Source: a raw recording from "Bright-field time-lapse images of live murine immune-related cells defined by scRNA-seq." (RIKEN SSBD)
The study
The depositors filmed single live mouse cells without labels, then isolated each with an automated cell picker and assigned its type by single-cell RNA sequencing. One set covers three cell lines (T cell, leukemia, hematopoietic progenitor), the other primary blood mononuclear cells (CD4+ T, CD8+ T and B cells).

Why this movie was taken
It is one of many recordings in a collection that pairs each cell's bright-field images with its sequenced type; it was not chosen for any event. This cell was assigned to the T cell line; the lines were apparently imaged as a mixture (inferred from the file name). Greyscale transmitted light, Nikon Ti2-E, 20x objective, one focal plane; brightness is optical contrast that depends on focus, not a reporter. 30 frames, 1 min apart, 0 to 29 min. The field is a 32 x 32 µm crop, enlarged 4x to 400 x 400 pixels (0.08 µm per pixel), so fine detail is limited. The crop appears to be re-centred on the cell in each frame, so travel across the dish cannot be read. No treatment is recorded; medium, temperature and substrate are unknown.

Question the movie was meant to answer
What do the shape, outline and internal bright-field texture of a cell of this type look like over about half an hour, and do they change?

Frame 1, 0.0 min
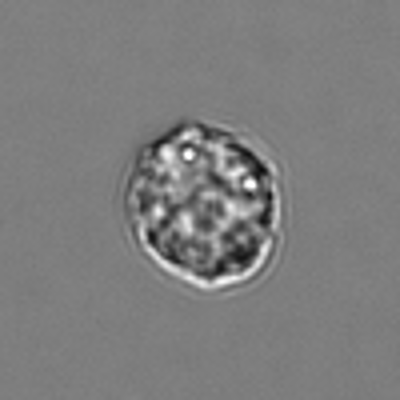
The subject is one living cell of a mouse T cell line, unlabelled, so its contrast comes from refractive-index differences and focus. A lymphoid line cell of this kind normally has a large nucleus within a thin layer of cytoplasm holding mitochondria, vesicles and sometimes lipid droplets. Beneath its membrane lies an actin-myosin cortex: even tension there keeps the cell round, while local weakening or actin growth lets it bleb, ruffle or polarise to crawl. The recording asks how steady that outline and internal texture are over half an hour without any recorded stimulus; the sequenced identity says what the cell is, not what it will do.

At the start the cell is rounded and unpolarised, about 12 by 13 µm, large compared with a resting blood T cell and in keeping with a growing line. It shows no lamellipodium or uropod, so the cortex is probably under fairly even tension, though slight corners in the outline hint at local unevenness. The lower margin is smooth and refracts much more strongly than the upper one, so the cell may be steeper or slightly tilted there. The continuous edge suggests an intact membrane. Two compact, highly refractile bodies near the periphery are probably lipid droplets or dense vesicles. The coarse mottling is likely organelles and chromatin superimposed; no nuclear boundary can be traced with confidence, so cell-cycle stage remains open.

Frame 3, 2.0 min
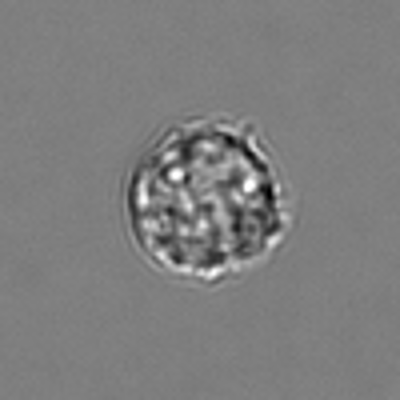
The cell stays rounded and about the same size, but its surface is probably starting to remodel. By 2 min thin, pale irregular flaps stand outside the dark edge along the top and right side, where the outline was smoother at 0 and 1 min. Small actin-driven ruffles, or shallow blebs where membrane lifts off the cortex, could each produce this within a minute. The flaps show in only one frame, so a focus shift that brings a different level of the cell edge into view could also contribute. No side has become a leading edge, so the cell is not yet polarised.

Inside, the mottling rearranges from minute to minute. Organelles may be moving, but rolling of a loosely attached cell or focus drift would also reshuffle a single-plane view. A refractile body on the left can be followed, shifting by roughly 2 µm. The right-hand one is ambiguous at 1 min, so its persistence is only likely, and separate transport cannot be told from rotation.

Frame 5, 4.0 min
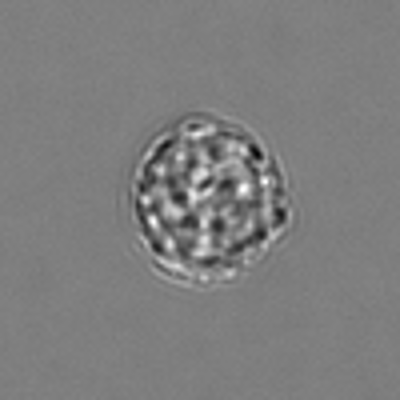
The cell is now remodelling its surface in short-lived local bulges, most simply explained by blebbing. At 3 min a rounded protrusion about 3 µm wide stands out at the lower margin, where the edge was only slightly uneven a minute before. By 4 min it has gone, leaving a broad, shallow rim there, while a small bulge has formed at the opposite pole and a corner on the right. In other cells, cytoplasmic pressure inflates a bleb within tens of seconds where membrane detaches from the cortex, then new actin and myosin pull it back over a minute or two, which fits this pace. Actin ruffles remain possible, and rotation could have hidden the bulge rather than retracted it.

A discrete bulge makes focus alone a weaker explanation for the earlier flaps. The scattered sites and rounded body argue against stable polarity. The texture has reshuffled so much that the two refractile bodies can no longer be matched with confidence.

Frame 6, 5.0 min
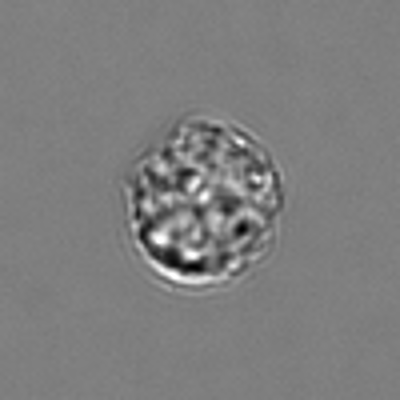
The cell keeps remodelling its surface, and its two sides look clearly different again, as they did at the start. The small bulge at the upper pole has become a broader lobe, set off from the left shoulder by a notch and filled with fine granular texture. A bleb that widened as membrane peeled further from the cortex, letting cytoplasm in, would do this within a minute; an actin-driven protrusion is also possible. The right-hand corner has smoothed away, though pale folds persist at the lower right, so activity is still scattered.

On the opposite, lower-left side, the shallow double rim has given way to one smooth, strongly refracting margin, much like the one that lined the lower side at 0 and 1 min and had dulled by 4 min. The cortex there may have pulled the rim back in, or the cell may have tilted and brought a steeper edge into focus. A ruffled pole facing a smooth one could be early polarisation, but such a rim has already come and gone once, the body remains round and about 12 by 13 µm, and one frame cannot separate polarity from rolling.

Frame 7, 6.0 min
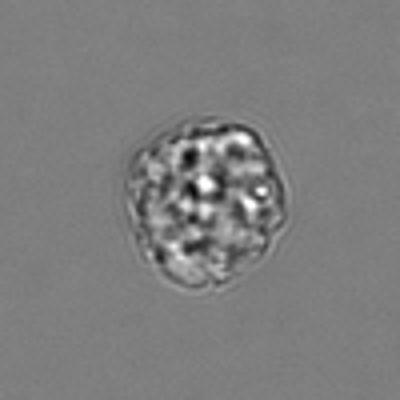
The cell does not hold the two-sided shape it had a minute ago, which weakens the idea of early polarisation and fits blebbing that keeps changing site. The lower-left margin, then smooth and strongly refracting, is now thin-edged. Beside it at the lower pole lies a pale, nearly textureless lobe about 3 to 4 µm wide, separated by a narrow cleft from a smaller one. Such clear lobes are what fresh blebs look like when fluid cytoplasm enters ahead of organelles; the cleft is probably where membrane stays tethered to the cortex. A membrane fold could look similar.

At the upper pole, the notched lobe has merged into a smoother margin, perhaps as the cortex re-formed beneath it, while a small corner has returned on the right and pale folds edge the left. Tilting or a focus change could explain part of this, especially the lost bright margin. A refractile body near the right edge appears to persist, shifted about 1 µm, but the rest of the texture cannot be matched. The body stays round, about 13 µm across.

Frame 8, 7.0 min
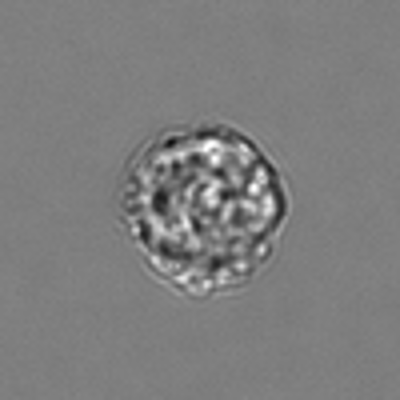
The cell has replaced the clear lobes at its lower pole within a minute, which supports reading them as short-lived blebs. Small granular beads now fill that margin, the cleft is gone, and only a nub about 1 to 2 µm wide projects. As actin and myosin pull a bleb back, its surplus membrane typically crumples into small folds and organelles can re-enter the space, so the beads may be either. A small bulge also stands at the lower right, below the previous corner.

The upper right margin is now smooth and dark while the lower and left margins are uneven, roughly the reverse of the arrangement at 5 min. Either cortical activity moved or the cell rolled, carrying a ruffled side with it; stable polarity is therefore not shown, nor fully excluded.

Finer texture throughout the cell suggests that focus or tilt changed too, and could account for some of the beading. The refractile body near the right edge can no longer be matched with certainty. The cell remains round, about 13 µm across.

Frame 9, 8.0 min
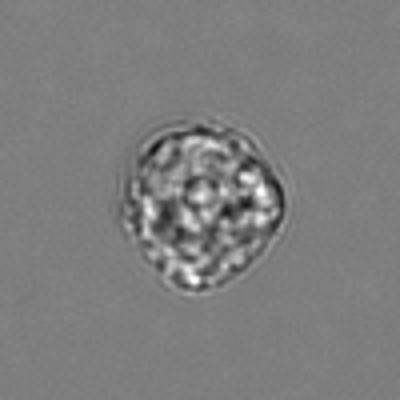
The cell has smoothed its lower side, which fits the cortex completing the retraction suggested at 7 min. The row of beads, the small nub and the lower-right bulge are gone. A continuous, dark-edged margin replaces them, running nearly straight from the right side to a blunt lower pole. Myosin tension in re-formed cortex could flatten the edge this way, although slight rolling could also turn the beaded surface out of view.

Remodelling has not stopped. Small beads remain on the left margin, and a shallow pale rim now stands outside the dark edge at the upper right, which was smooth a minute ago, perhaps a new low bleb or fold. The outline is more angular but still about 13 µm across, with no leading edge.

Near the centre, a dark-rimmed round body 2 to 3 µm wide has become distinct where a less defined bright patch lay. It may be a vacuole, a nucleolus or overlapping organelles, and a focus change could have sharpened it.

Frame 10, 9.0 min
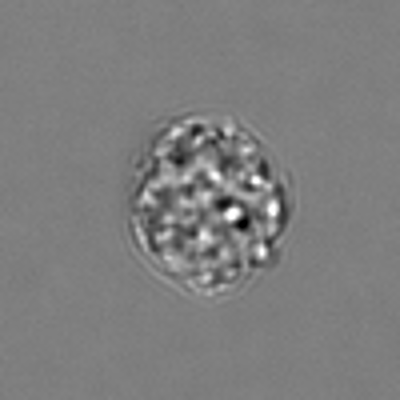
The cell has started bulging again on its right side, so the smooth lower margin at 8 min was only a brief lull. The nearly straight lower-right edge is now broken by a notch, with a dark-edged shoulder above it and a faint, low-contrast flap about 1 to 2 µm wide just outside it. A new bleb beside membrane still held to the cortex would look like this, though a ruffle could too. The beads on the left margin have given way to a smooth double rim at the lower left, while small pale folds now edge the upper left. Activity is again scattered, and the body remains rounded with no leading edge.

The dark-rimmed central body is no longer recognisable, which weakens its reading as a lasting vacuole or nucleolus. A highly refractile body about 1.5 µm wide now stands out right of centre, probably a lipid droplet or dense vesicle. Rolling or a focus change could have brought it into view, so new formation is not shown.

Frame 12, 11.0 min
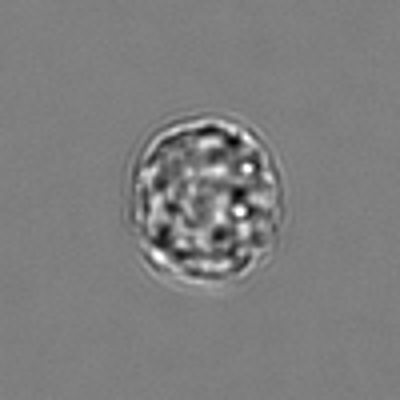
The cell pulls in the bulge on its right side within a minute and then smooths into an even oval, which fits cortex re-forming beneath a bleb and evening out its tension. By 10 min the notch and faint flap have gone, leaving one blunt corner between nearly straight edges. By 11 min that corner has smoothed too, leaving a body about 11.5 by 13.5 µm whose upper half has a continuous, strongly refracting rim. Activity persists below, where a shallow pale crescent lies outside the dark edge of the lower pole and small folds flank it, probably new low blebs or ruffles. There is still no leading edge.

The refractile body right of centre persists, probably with a second one above it, about 3 µm apart throughout. They shift by about 1 µm by 10 min and less afterwards, as expected of lipid droplets or dense vesicles held in crowded cytoplasm. Their near-constant positions from 10 to 11 min argue against large rolling then, so the smoothing is probably real remodelling. Focus may still explain part of the brighter rim and reshuffled texture.

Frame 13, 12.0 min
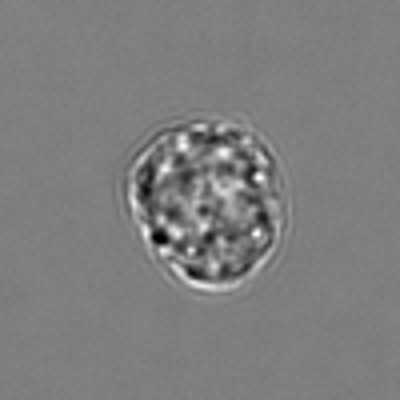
The cell evens out its lower pole while its upper pole becomes uneven, so surface remodelling continues without a lasting front or rear. The pale crescent and folds below have given way within a minute to one smooth, strongly refracting margin, as expected if the cortex drew in low blebs. The upper rim, continuous at 11 min, is now broken by small beads, probably folds or granules near the surface. The left shoulder has a blunt corner above a nearly straight edge, and a faint flap interrupts the right edge.

Rolling or a focus change is a strong alternative, because much of the texture has rearranged, although its grain is no finer or coarser than a minute ago. Two refractile bodies on the right are probably the same pair, but both lie nearer the edge and their separation has grown from about 3.5 to 4.4 µm, through tilt or independent movement.

As at 11 min, high-contrast granules ring a lower-contrast centre, which may be the nucleus surrounded by organelles, though no boundary is clear.

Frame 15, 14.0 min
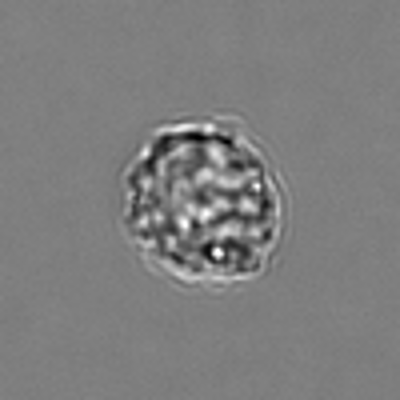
The cell keeps shifting its surface activity from place to place, and its overall shape shifts too: it rounds up from about 12 by 14 µm to nearly 13 µm each way by 13 min, then draws out slightly along a slanted axis, to about 12 by 13.5 µm, by 14 min. By 13 min the smooth lower margin has become pale and beaded at its right end, and small folds and a low bulge stand at the upper right. By 14 min a continuous, strongly refracting rim covers most of the upper pole, perhaps re-tensioned cortex, while the left margin has turned beaded and faint flaps lie outside the upper right and the lower pole. Blebbing or small ruffles still fit, with no lasting front.

The two refractile bodies probably persist but separate further, from about 4.5 to 6 µm in the last minute. The lower one moves about 2 µm towards the lower pole while the upper barely shifts. In-plane rotation cannot do this; organelle transport or out-of-plane rolling could.

Coarse wavy bands now cross the centre, so its reading as a nucleus is weaker, though focus may contribute.

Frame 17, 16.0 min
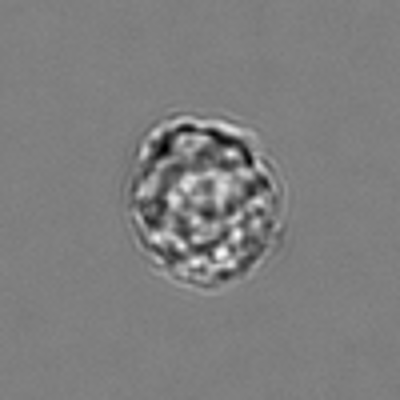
The cell rounds up briefly and then lengthens, pushing out a broad cap at its upper pole. At 15 min it is nearly circular, about 13 µm across, with a smooth refracting lower margin and only a small corner on the right. A minute later it measures about 12 by 14 µm. The cap, roughly 9 µm wide, has a thick dark edge and is set off by a notch on the right, while the lower pole is thin-edged and granular. Local cortical weakening under contractile pressure could produce this, as could broad actin-driven protrusion. A similar elongation at 12 min reversed, so polarity cannot be inferred from one frame, and tilting of an oval cell remains possible.

The lower refractile body probably stays in place but loses contrast, suggesting a shift in depth. The upper one is matched only to 15 min. A rounded, paler central region partly framed by darker arcs reopens the possibility of a nucleus, but no boundary is clear.

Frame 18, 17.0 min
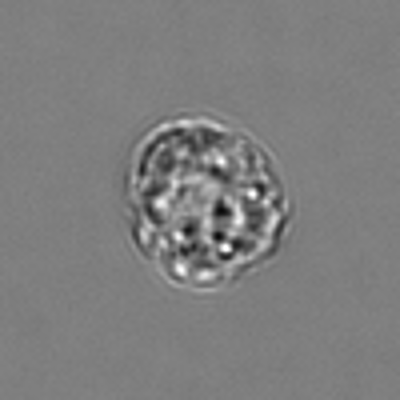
The cell loses the broad cap at its upper pole within a minute, so this was another transient shape rather than a lasting front. The notch on the right has filled into a smooth, thin-edged shoulder, while the cap's thick dark edge has faded to a thinner rim on the upper left. Cortex re-forming under the cap could do this, as could tilting.

The lower pole now projects as a lobe about 5 to 6 µm wide, set off by a cleft on each side. Unlike the clear lobes at 6 min, it contains refractile granules, so if it is a bleb, organelles have already entered; cortical constriction beside it is also possible. A dark-edged shoulder stands at the lower right and a fold at the lower left.

The lower refractile body holds its place within about 0.5 µm and regains contrast. Another, near the right edge, may be the former upper one. Several bodies sharpen together, suggesting a focus or depth change. A finer-textured central patch remains, perhaps nucleus, still without a traceable boundary.

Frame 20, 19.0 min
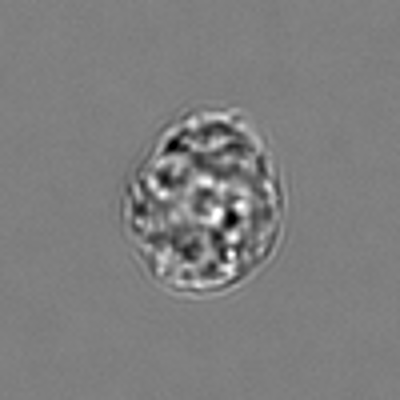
The cell keeps deforming its upper pole, and that pole now tapers. At 18 min a broad cap with a thick dark edge stands there, much like the one at 16 min but notched on the left instead of the right. By 19 min the cap has narrowed into a blunt, bead-edged taper with a tiny flap at its tip, and the cell measures roughly 12 by 14.5 µm. Repeated bulging at one pole suggests locally weaker cortex or a brief bias in protrusion, but rolling could present the same shape, and no lamellipodium or uropod has formed.

The lower lobe and its clefts have disappeared by 18 min, and a smooth refracting rim lies there by 19 min, as expected if the cortex re-formed. Small folds persist on the left.

The lower refractile body stays nearly still to 18 min while the right-hand one comes about 1 µm closer. At 19 min a body lies within about 0.5 µm of the lower one's place and another about 1 µm inward of the right-hand one, so both may persist and large in-plane rotation is unlikely, although neighbouring granules are rival matches. Coarse granules replace the finer-textured centre, so the nucleus remains unidentified, though focus may contribute.

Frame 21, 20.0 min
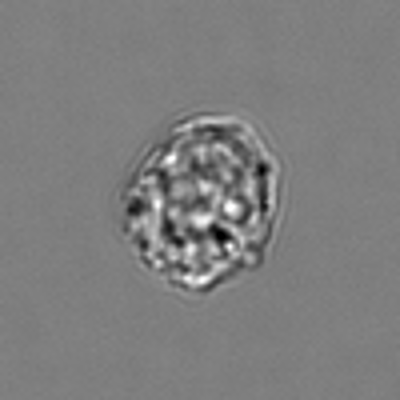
The cell gives up its tapered upper pole within a minute, so this shape too was transient. The bead-edged taper and its tip flap have become a blunter cap with a smooth double rim, stepped on the left where it meets the shoulder. Cortex re-forming beneath the earlier bulge could do this, although tilting could present a similar edge. The body shortens only slightly, to about 12 by 14 µm.

Activity has reappeared at the lower right, where a small round bead about 1 to 1.5 µm wide sits at a new notch in the formerly smooth margin, probably a small bleb or membrane fold. The lower left margin is now beaded, while a thin pale rim lies outside a dark band on the right. Sites remain scattered, with no leading edge.

A dark-ringed refractile body right of centre probably matches one seen a minute ago, shifted by about 0.5 µm, which argues against large in-plane rotation. Most other texture cannot be matched, so a depth change remains possible.

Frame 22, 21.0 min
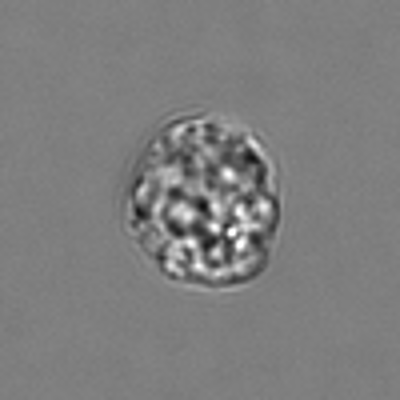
The cell moves its main deformation from the upper pole to the lower one, again without settling on a front. The smooth double-rimmed cap above has become a thin-edged, granular curve within a minute. Below, the tapered margin has broadened into a lobe about 9 µm wide, set off by a notch on the left and a shallower one on the right. The lobe is full of refractile granules, so if cortical weakening let it bulge, cytoplasm with organelles moved in too; cortical constriction at the notches could also shape it.

The small bead at the lower right is gone, and a granule-filled bulge about 3 to 4 µm wide stands above its site. A pale, low-contrast flap lies in the left notch, probably a shallow bleb or fold. The body stays about 12 by 14 µm.

The refractile body right of centre now has several possible matches, so it no longer tests for rotation. Rolling or a depth change could explain much of this reversal. A pale patch framed by dark spots left of centre remains unidentified.

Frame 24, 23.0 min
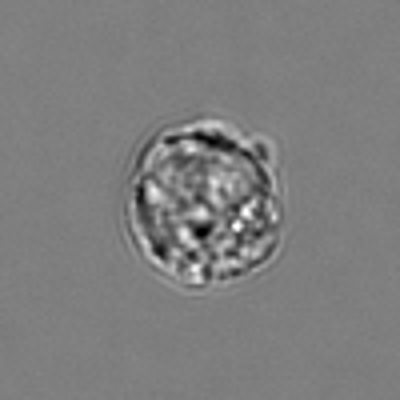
The cell draws in its lower lobe within a minute, then blebs again at the opposite pole. At 22 min both notches are gone and the body is a smoother oval, about 11 by 14 µm, with a stepped, strongly refracting cap above. By 23 min it is rounder, about 12 by 13 µm. A pale crescent some 5 µm wide now lies outside a dark arc at the upper pole, beside a separate round bulge about 2 µm wide. Membrane lifted off a cortex that keeps the body's curve would look like this, although the arc itself may be only an optical edge. A small pale lobe also projects from the lower pole, so activity remains scattered.

Two refractile bodies on the right probably persist from 22 to 23 min, each shifting by about 1 µm or less, which makes large rolling less likely. Finer texture fills the upper half, with coarser granules below: possibly nucleus and organelle-rich cytoplasm, but no boundary closes and focus may contribute.

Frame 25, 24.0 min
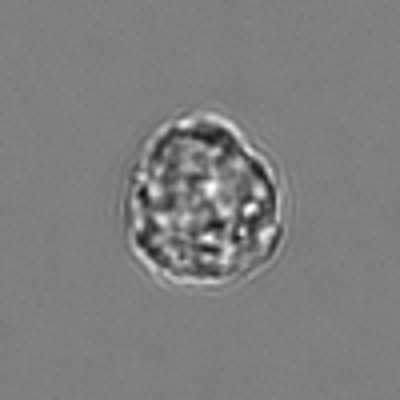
The cell reshapes its upper pole from separate blebs into one broad dome, while smoothing its lower side. The pale crescent and the round bulge beside it have given way within a minute to a cap about 8 µm wide, with a continuous refracting rim and a shallow dip on the right, near the bulge's former site. Cytoplasm may have filled the crescent while cortex re-formed beneath the bulge, though broad actin-driven protrusion is possible. The small lower lobe is gone, leaving a smooth rim, as expected after retraction. The cell's proportions barely change, at about 12 by 13.5 µm, so the dome replaces the blebs without a real lengthening. Small beads on the left and a corner at the lower right persist as local unevenness, and no lamellipodium or uropod has formed.

The two refractile bodies on the right probably remain about 2 µm apart, each shifting by roughly 0.5 µm or less, which argues against large rolling. Coarser patches now interrupt the fine-textured upper half, weakening its reading as nucleus, although focus may contribute.

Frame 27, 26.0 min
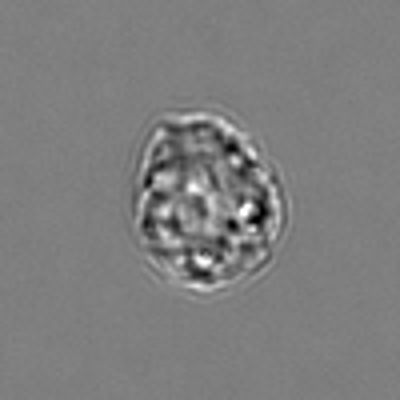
The cell pulls its surface into corners and then rounds most of them off within a minute, so strain in the cortex is probably still local and short-lived. By 25 min the dip on the right of the dome has become a nearly straight edge about 8 µm long, running from a peaked upper pole to a sharp corner on the right. Membrane and cortex stretched taut between two protruding points could look like this; actin growth or a brief attachment to the dish might form the points. By 26 min the right side is a curved, beaded double rim and the upper pole is blunt. A corner with a shallow dip now marks the upper left, while the lower pole tapers slightly. The body measures about 12 by 14 µm, with no stable front.

The two refractile bodies on the right probably persist 1.5 to 2 µm apart, and a central spot drifts only about 0.7 to 0.8 µm per minute. Large rolling is therefore unlikely, although focus may explain the stronger contrast of the texture. The nucleus remains unidentified.

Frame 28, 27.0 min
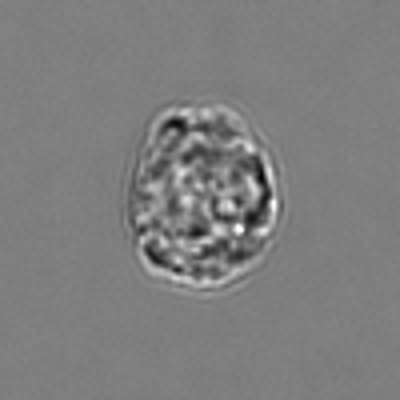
The cell bulges again at its upper pole, where the corner and dip of a minute ago have given way to a broad, blunt cap about 8 µm wide. On its right, the cap is pale and lies outside a refracting line that continues the curve of the body. A shallow bleb lifted off the cortex would look like this, though a ruffle or an optical edge could too. The tapered lower pole has also broadened into a granule-filled lobe with a notch on its left, perhaps where the cortex is constricting. Deformation at both poles still gives no front or rear, and the body stays about 12 by 14.5 µm.

The two refractile bodies on the right probably remain about 2 µm apart but both shift inward by 1 to 1.5 µm, more than in recent minutes, so modest rolling may have contributed. Finer granules fill the centre, partly framed by arcs; this could be nucleus, but a focus change could also explain it.

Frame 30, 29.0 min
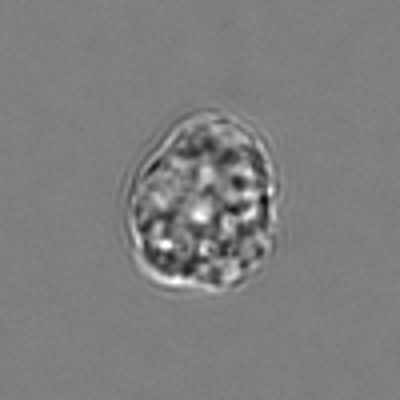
The cell ends the recording still reshaping its surface without settling into a crawling shape. By 28 min the cap has smoothed and the notch beside the lower lobe has gone, as expected if the cortex re-formed there, while a corner with a faint flap projects at the lower right. By 29 min that corner has given way to a granule-filled, uneven bulge. The upper pole now tapers beside a nearly straight left edge, perhaps cortex under local tension. The smooth, strongly refracting lower-left rim lasts through both minutes.

The two refractile bodies on the right stay about 2 µm apart to 28 min, shifting by roughly 0.5 µm, but cannot be matched at 29 min. Rolling or a depth change may therefore contribute to the last shape.

Over half an hour the cell has lengthened modestly: it averages about 1.1 times as long as wide in the first half and 1.2 times in the second, and ends near 11.5 by 14 µm. The long axis has stayed within about 30° of one direction since 16 min, so a weak, two-ended bias has built up, although the cell keeps a continuous edge and shows no division or lasting front. Blebbing remains the likeliest explanation for the short-lived bulges, with ruffling and tilting not excluded. The nucleus was never securely identified.

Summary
A T cell line cell holds its shape through a contractile actin-myosin cortex beneath the membrane. In other cells, where membrane detaches or the cortex weakens, pressure inflates a bleb for about 10 to 30 s, and new cortex then retracts it over 1 to 2 min (PMC4632591). This cell probably does so repeatedly. It starts rounded, about 12 by 13 µm, and slightly cornered. From 2 to 4 min flaps appear and a bulge at the lower margin comes and goes within a minute. Clear lobes at the lower pole at 6 min become beaded folds by 7 min and a smooth edge by 8 min, the most bleb-like sequence. The cell then alternates between rounding (13, 15 and 23 min) and broad deformations: upper caps at 16, 18, 24 and 27 min, a taper at 19 min and a granule-filled lower lobe at 21 min. Beneath these quick changes it slowly lengthens along one axis, ending near 11.5 by 14 µm with an uneven lower-right bulge. No lasting front, uropod or division appears. Ruffling, tilting and focus changes remain alternatives for individual shapes.

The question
The movie answers this partly. The cell stays rounded to oval with a continuous edge, but its outline changes almost every minute: cornered at 0 min, beaded below at 7 min, nearly round at 13 min, lobed at 21 min and tapered at 29 min. One slow trend stands out: the cell averages about 1.1 times as long as wide in the first half and 1.2 times in the second, with a brief return towards round at 23 and 24 min. After 16 min the long axis holds its direction within about 30°. The texture stays mottled with a few refractile bodies. Its grain varies only slightly and without trend, while its arrangement is largely new each minute. How much of that is organelle movement is unclear, because one plane cannot exclude tilting or defocus. One cell cannot show what is typical: three other cells assigned to this line were also rounded to oval but larger and did not lengthen, while one leukemia-line cell was nearly twice as long as wide.

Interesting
1. The cell deforms its surface without polarising, yet gains a weak axis. Both poles stand further out after 16 min and the flanks draw in, which could mean locally weak cortex at the poles, a contractile flank or an abortive attempt at polarity. The lengthening is fairly certain and blebbing is likely; the cause of the axis is only a guess. T cells usually crawl with lamellipodia, and lowering Arp3 reduced cortical tension and made them bleb (PMC7028084), so a soft cortex is one possibility. Imaging F-actin and membrane every few seconds, with and without blebbistatin, would separate blebs from ruffles.

2. Refractile bodies keep to the right side from 9 to 28 min, where about nine in ten of the strongest interior spots lie, while the outline changes. A likely pair stays about 2 µm apart from 24 to 28 min. This makes sustained rolling unlikely, though short tilts remain possible. They could be lipid droplets or dense vesicles gathered on one side of the nucleus, perhaps near the centrosome, which is tethered to the nucleus in resting lymphocytes (PMC4802043). Confidence is good for the one-sidedness, moderate for the persistence of single bodies and low for their identity. A neutral-lipid dye, a lysosome dye, a centrosome marker and three-dimensional tracking would test this.

3. The lower lobe looks clear at 6 min, but those at 17 and 21 min contain granules. This may reflect bleb age or cortical constriction rather than detachment. Confidence is low, because depth alters contrast. Fast z-stacks with membrane, cortex and organelle labels would show when granules enter.

